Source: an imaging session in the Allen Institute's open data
# Somatostatin cells that prefer a small patch of motion, and four that respond to the same motion conflict

Somatostatin-expressing (Sst) interneurons are usually described as the part of visual cortex that adds things up. They pool activity over a wide region, respond best to large uniform stimuli, and return the total as inhibition. In this mouse, Sst cells in primary visual cortex (V1) behaved differently when shown moving dots. Most responded strongly to a small patch, and lost about 70% of that response when the dots filled the screen.

Four V1 cells did something more specific. They responded when the patch moved up and to the left while everything around it moved right. In two, this response was six to nine times the response to the patch alone, and it all but vanished when both motions were reversed. Nine of their neighbours instead preferred patch and surround to move together.

## The cells and the experiment

Other work has established that upper-layer Sst cells are excited mainly by nearby pyramidal cells, through synapses that strengthen with repeated firing. They inhibit pyramidal dendrites, are often electrically coupled to one another, and are themselves inhibited by interneurons that express vasoactive intestinal peptide, or VIP (reviewed by Yavorska and Wehr, 2016). Because they responded well to large gratings, they were proposed as the source of surround suppression, the weakening of a neuron's response as a stimulus grows beyond its receptive field (Adesnik and colleagues, 2012).

Here a 107-day-old male mouse with the calcium indicator GCaMP6f in its Sst cells watched a screen for 69 minutes, head-fixed but free to run and with no task. V1 and three higher visual areas were imaged together: anterolateral (AL), rostrolateral (RL) and anteromedial (AM). Each had an upper plane at 108–128 µm and a lower one at 206–246 µm. Of 121 distinct cell bodies, 77 showed clear activity: 19 in V1, 24 in AL, 12 in RL and 22 in AM.

After receptive field mapping, large drifting gratings, and two minutes each of grey and black, the mouse saw 2,024 one-second displays of bright dots on black, half a second apart. The dots occupied a central patch (about 25° wide, by my estimate), the whole screen, or a patch and a surround moving in different directions. Coherence, the share of dots moving together, was 100%, 60% or zero. Responses below are percentage rises in fluorescence above rest, averaged from 0.3 to 1.1 seconds after onset. Their absolute sizes are approximate, because background glow and stray screen light had to be subtracted. Shaded bands in the figures are standard errors across cells.

## 1. Sst cells centred on the patch are suppressed by its surround

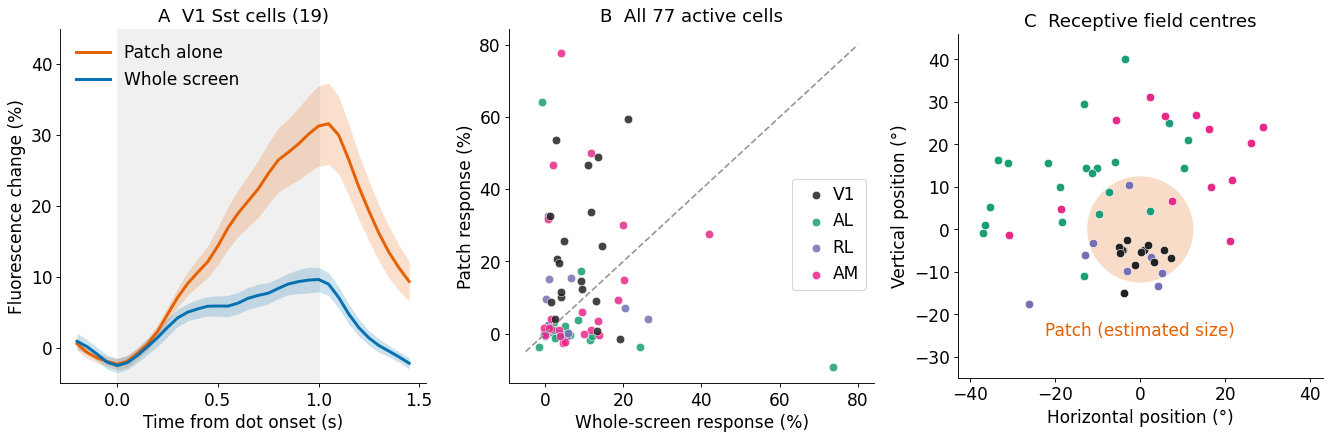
Fifteen of the 19 V1 cells responded significantly more to the patch than to the whole screen, and three did the reverse. The average response was 23% to the patch and 9% to the screen. Among the fifteen, the median loss was 72%. The two responses started together and separated by 0.2 seconds. The patch response then climbed for the full second, which could reflect strengthening synapses or simply the build-up of calcium.

The loss was 69% when the mouse stood still, and 71% and 81% in the two halves of the dot sequence. It was 61% with wholly incoherent dots, so it did not need a shared direction. A full screen is brighter, and after one second the pupil was 32% wider on patch trials. But the pupils were still equal when the neural responses separated, and the preference held between trials of similar pupil size. A retinal effect of the extra light remains possible.

These cells could respond to large stimuli. Large gratings on grey evoked 24% in the stationary mouse, twice the response to full-screen dots even in the dots' first five minutes. That need not mean gratings escape suppression, since the small, brief gratings used for mapping evoked at least as much over the first 0.4 seconds.

The higher areas look different at first. Only 15 of their 58 cells preferred the patch, and 33 preferred the screen. Much of this is a matter of where the cells were looking. Mapped receptive fields lay a median 7° from the patch centre in V1, 12° in RL, 21° in AL and 27° in AM. Across areas, 18 of 23 cells with fields within 15° preferred the patch, against 6 of 32 farther out. AM supplied exceptions: two cells with fields over 30° away gave patch responses of 50% and 32%, and far less to the screen.

This agrees with Dipoppa and colleagues (2018), who found that Sst cells are size-tuned when a grating is well centred on them. The probable mechanism is inheritance. A surround weakens the local pyramidal cells, and the Sst cells that depend on them lose their drive. If so, firing by these centred Sst cells is unlikely to be what sustains suppression under full-screen dots.

## 2. Four V1 cells share one preferred motion conflict

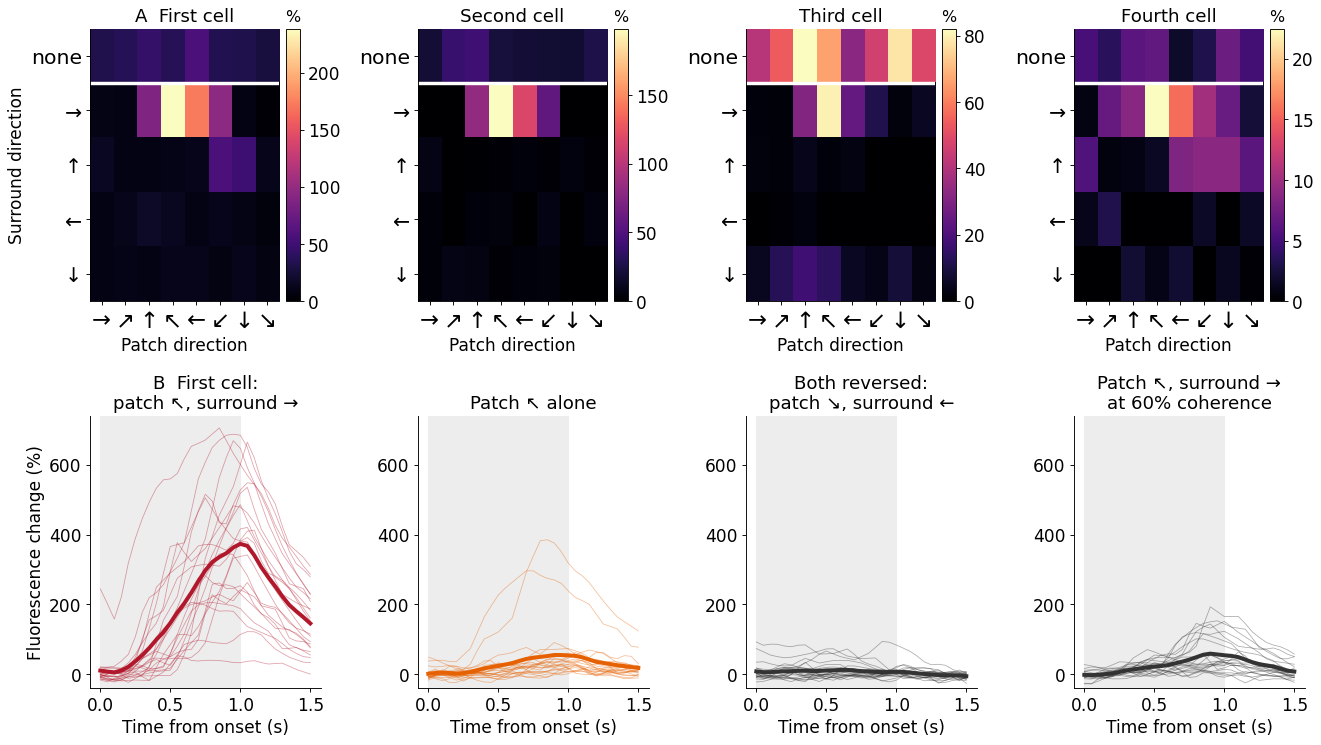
Of 32 fully coherent pairings of patch and surround direction, four V1 cells had the same favourite: patch moving up-left, surround moving right. Their responses were 239%, 198%, 80% and 23%. Each cell chose that pairing independently in odd and even repeats, and in early and late repeats.

In the two strongest cells, the ingredients did not predict the result. The up-left patch alone gave 37% and 22%, and up-left was neither cell's best direction. A whole screen moving right gave 10% and nothing. Reversing both motions preserves the angle of conflict, yet gave only 6% in each cell. These cells are therefore selective for a particular arrangement of motion. Tuning around that arrangement was smooth: with the surround still moving right, patches moving up, left or down-left evoked smaller but substantial responses. In the third cell, the right surround simply spared a patch response that most other pairings abolished.

The response was slow and dependable. In the two strongest cells it emerged after about 0.3 seconds and reached half its peak at 0.6 seconds. On 20 of 22 repeats, the first cell exceeded 99% of its own whole-screen responses. Lowering coherence to 60% cut the three largest responses by 75–89%, although the weakest cell was barely affected.

Behaviour does not account for this. The mouse happened to be still on all 22 repeats, and the pupil behaved as on other full-screen trials. The eyes drifted slightly with a rightward surround, but no farther for this pairing than for ineffective ones. Nor is this one cell seen several times. The four lay 79–352 µm apart, two at each depth, and differed in their responses to gratings and to the lone patch.

My guess is that they share input from a small group of pyramidal cells whose receptive fields straddle one edge of the patch and favour different directions on its two sides. Strengthening synapses would turn sustained firing in that group into a late, steep response. The three strongest cells fluctuated together across repeats of the same condition, with correlations of 0.38–0.60. That fits shared input, though electrical coupling could also contribute.

In the mouse superior colliculus, opposing motion boosts excitatory cells while any surround suppresses inhibitory ones (Barchini and colleagues, 2018). Here, cortical inhibitory cells carried a conflict signal. The patch never changed position, so the session cannot tell whether they respond to a moving figure or to one local border.

## 3. Many of their neighbours prefer agreement

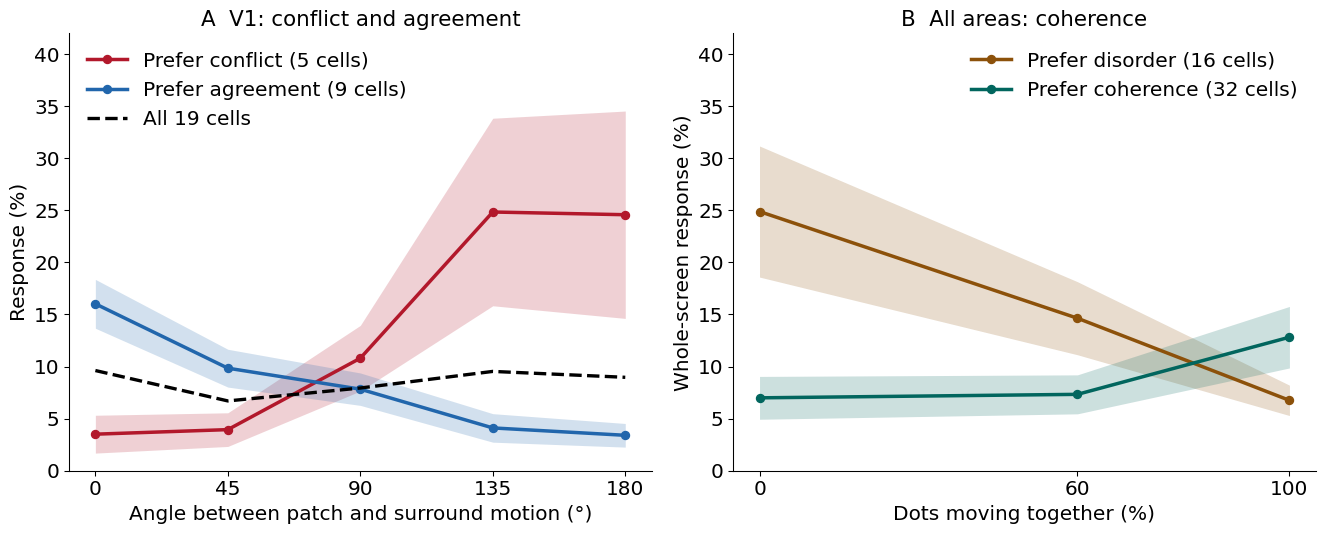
Five V1 cells, including those four, responded significantly more when patch and surround were in conflict. Averaged over all surround directions, their response rose from 4% with matched motion (an unbroken screen of dots) to 25% with opposed motion. Most of that rise came from the rightward surround. Nine other cells went the other way, falling from 16% to 3%, and six of them had the same favourite among the 32 pairings, the whole screen moving down. Both trends recurred, more weakly, on separate trials at 60% coherence.

Across all 19 cells, the average was 9.6% for matched motion and 9.0% for opposed motion, but this flat line hides large swings. An opposed patch more than doubled the average when the surround moved right, and halved it across the other three surrounds. The four conflict cells' favourite pairing raised it to about 35%, five times its level for the other pairings. Without the two strongest cells, opposed motion cut the average by more than half. Most conflicts therefore lowered Sst activity in this piece of V1, while a few raised it sharply.

In 13 of the 19 V1 cells, the response to the two motions reproducibly departed from a sum of separate patch and surround effects, as even a simple firing threshold could cause. The same was true of 13 of 58 higher-area cells. In those areas, 18 cells favoured agreement and only two favoured conflict, though many of their fields missed the patch.

Preference for agreement has a simple probable cause: a cell pools inputs tuned to one direction, and crosses threshold best when both regions supply it. Preference for conflict could come from inputs with different tuning in different places, or from pyramidal cells that escape suppression when their surround moves differently. That both kinds sit within a few hundred micrometres suggests that Sst cells sample the surrounding pyramidal population selectively.

## 4. One in five cells prefers disordered motion

Coherence also divided the population, as the right-hand panel above shows. Thirty-two cells favoured fully coherent motion and 16 favoured noisier motion, with both kinds in V1, AL and AM. On whole-screen trials not used to sort them, the second group responded with 7% at full coherence, 15% at 60% coherence and 25% at zero. All 16 responded more to pure noise than to uniform flow averaged over directions, and ten more than to flow in their best direction. The first group gave 13%, 7% and 7%, so 60% coherence was on average no better for them than none.

The two kinds were unevenly spread in depth. Fourteen of the 16 cells that preferred disorder lay in the upper planes, compared with 14 of the 32 that preferred coherence. Chance would rarely give this split (p about 0.01), but I noticed it after the fact and it needs repeating.

Coherence and direction mattered mainly for large displays, even among cells that preferred the patch. Direction significantly affected 46 cells when dots filled the screen, but only six with the lone patch. Coherence affected the lone-patch response in just three cells.

A cell that pools all directions might prefer noise because noise engages every input a little, while uniform flow engages a few inputs that then suppress one another. Alternatively, incoherent dots may simply flicker more. The disorder-preferring cells had about twice the median grating response of the coherence-preferring cells, which would fit a liking for rapid changes in brightness, but that difference was not significant.

## 5. Running more than doubles patch responses in the higher areas

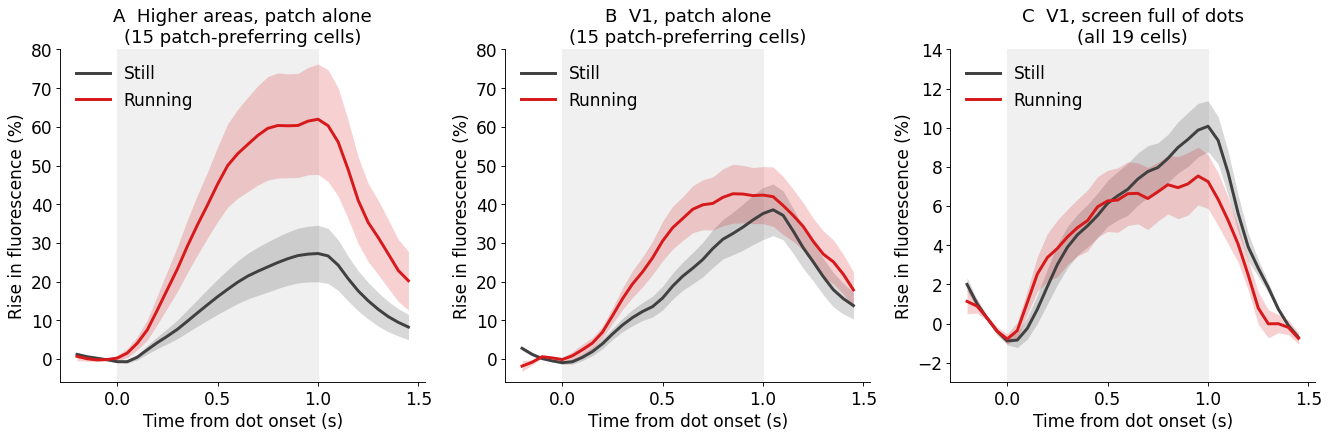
The mouse ran on 19% of dot trials, typically at 6 cm/s, and its pupil was then 36% wider. In the 15 patch-preferring cells of the higher areas, running raised the patch response from 21% to 51%. Thirteen of the cells increased, and the group's increase appeared in all ten running bouts that could be compared with nearby still periods. Still trials with a similarly wide pupil gave only 25%, and the small shifts of gaze during running did not account for the boost. In V1 the equivalent change, from 26% to 30%, was not significant.

With dots filling the screen, V1 cells gained nothing from running. Their average response fell from 7.7% to 3.9%. Part of that fall may be optical, because silent cells also dimmed during running. Measured from just before each stimulus, as in the figure, the fall was only from 6.4% to 4.7% and was no longer significant. Yet the same V1 cells nearly doubled their grating response, from 38% on neighbouring still trials to 72% on the dozen trials with running, all of which came before the grating response faded. On a black screen, running left their average activity essentially unchanged.

Earlier studies found that running increases Sst responses to visual stimuli but has little effect in darkness (Pakan and colleagues, 2016), and that the increase is greatest for large gratings (Dipoppa and colleagues, 2018). The grating result fits, but full-screen dots show that size alone does not secure the boost. Probably running increases both pyramidal excitation and VIP inhibition of Sst cells, and the stimulus decides which prevails.

## 6. Responses fade over minutes, and a few cells mark the end of a stimulus

Most of these cells needed a pattern to be active. Mean fluorescence stood 34% above rest during the grating block and only 3% above it on the grey and black screens. One AM cell was the mirror image, at 19% on black and almost silent during gratings and dots.

The dots were most effective at first. With the mouse still, the response to a screen of dots averaged 16% in the first three minutes and 6% between 10 and 23 minutes. Sixty-five of the 77 cells declined, and the average fell in all four areas. Resting fluorescence fell by a median of only about 4% over that interval, which argues against bleaching as the main cause.

Waning arousal probably explains part of the decline. The mouse ran through most of the first 90 seconds, and even in the later period responses averaged 9% in the half minute after a run, against 5% after long stillness. A smaller decline remained when only trials just after running were compared. Because the dots followed two minutes of darkness, light adaptation and growing familiarity are both candidates for that remainder.

Some recovery took only seconds. Thirty of the 36 screen-preferring cells responded more after a lone-patch trial, which had rested most of the retina and widened the pupil. Their mean response rose from 11% to 15%.

Five cells, three in AL and two in AM, gave an extra rise when the full screen of dots disappeared, peaking 0.15–0.25 seconds afterwards. None in V1 did. The offset was also a sudden darkening, so input from cells that prefer light decrements is the simplest explanation.

## 7. Shared fluctuations follow preference more than distance

With stimulus condition, pupil size and slow trends accounted for, pairs of cells in the stationary mouse fluctuated together only weakly. Their correlation averaged 0.08 within an area and 0.03 between areas. Pairs at different depths were almost as correlated as pairs in one plane (0.07 against 0.08). Correlation fell from 0.09 within 100 µm to 0.05 beyond 300 µm, a trend that was not significant.

Similarity of tuning was the better predictor, with a rank correlation of 0.45 within areas. Two patch-preferring cells in different areas were as correlated (0.07) as a patch-preferring and a screen-preferring cell in the same area. This link between areas appeared only while the lone patch drove the cells: 0.15 on those trials, against 0.01 when dots filled the screen. The likely basis is excitation shared among regions that view the same part of the scene. Some of it may come from the stimulus itself, since the layout of the dots presumably varied between repeats.

## What this suggests

In this one mouse, neighbouring Sst cells responded to different things: a lone patch, uniform flow, disorder, or one particular clash of directions. No pyramidal or VIP cells were recorded, so the wiring proposed here is inference. It makes a testable prediction. Moving the patch by its own width should abolish or change the preferred conflict if the four V1 cells read a single border, and pyramidal cells with the same preference should be found close by, responding slightly earlier.

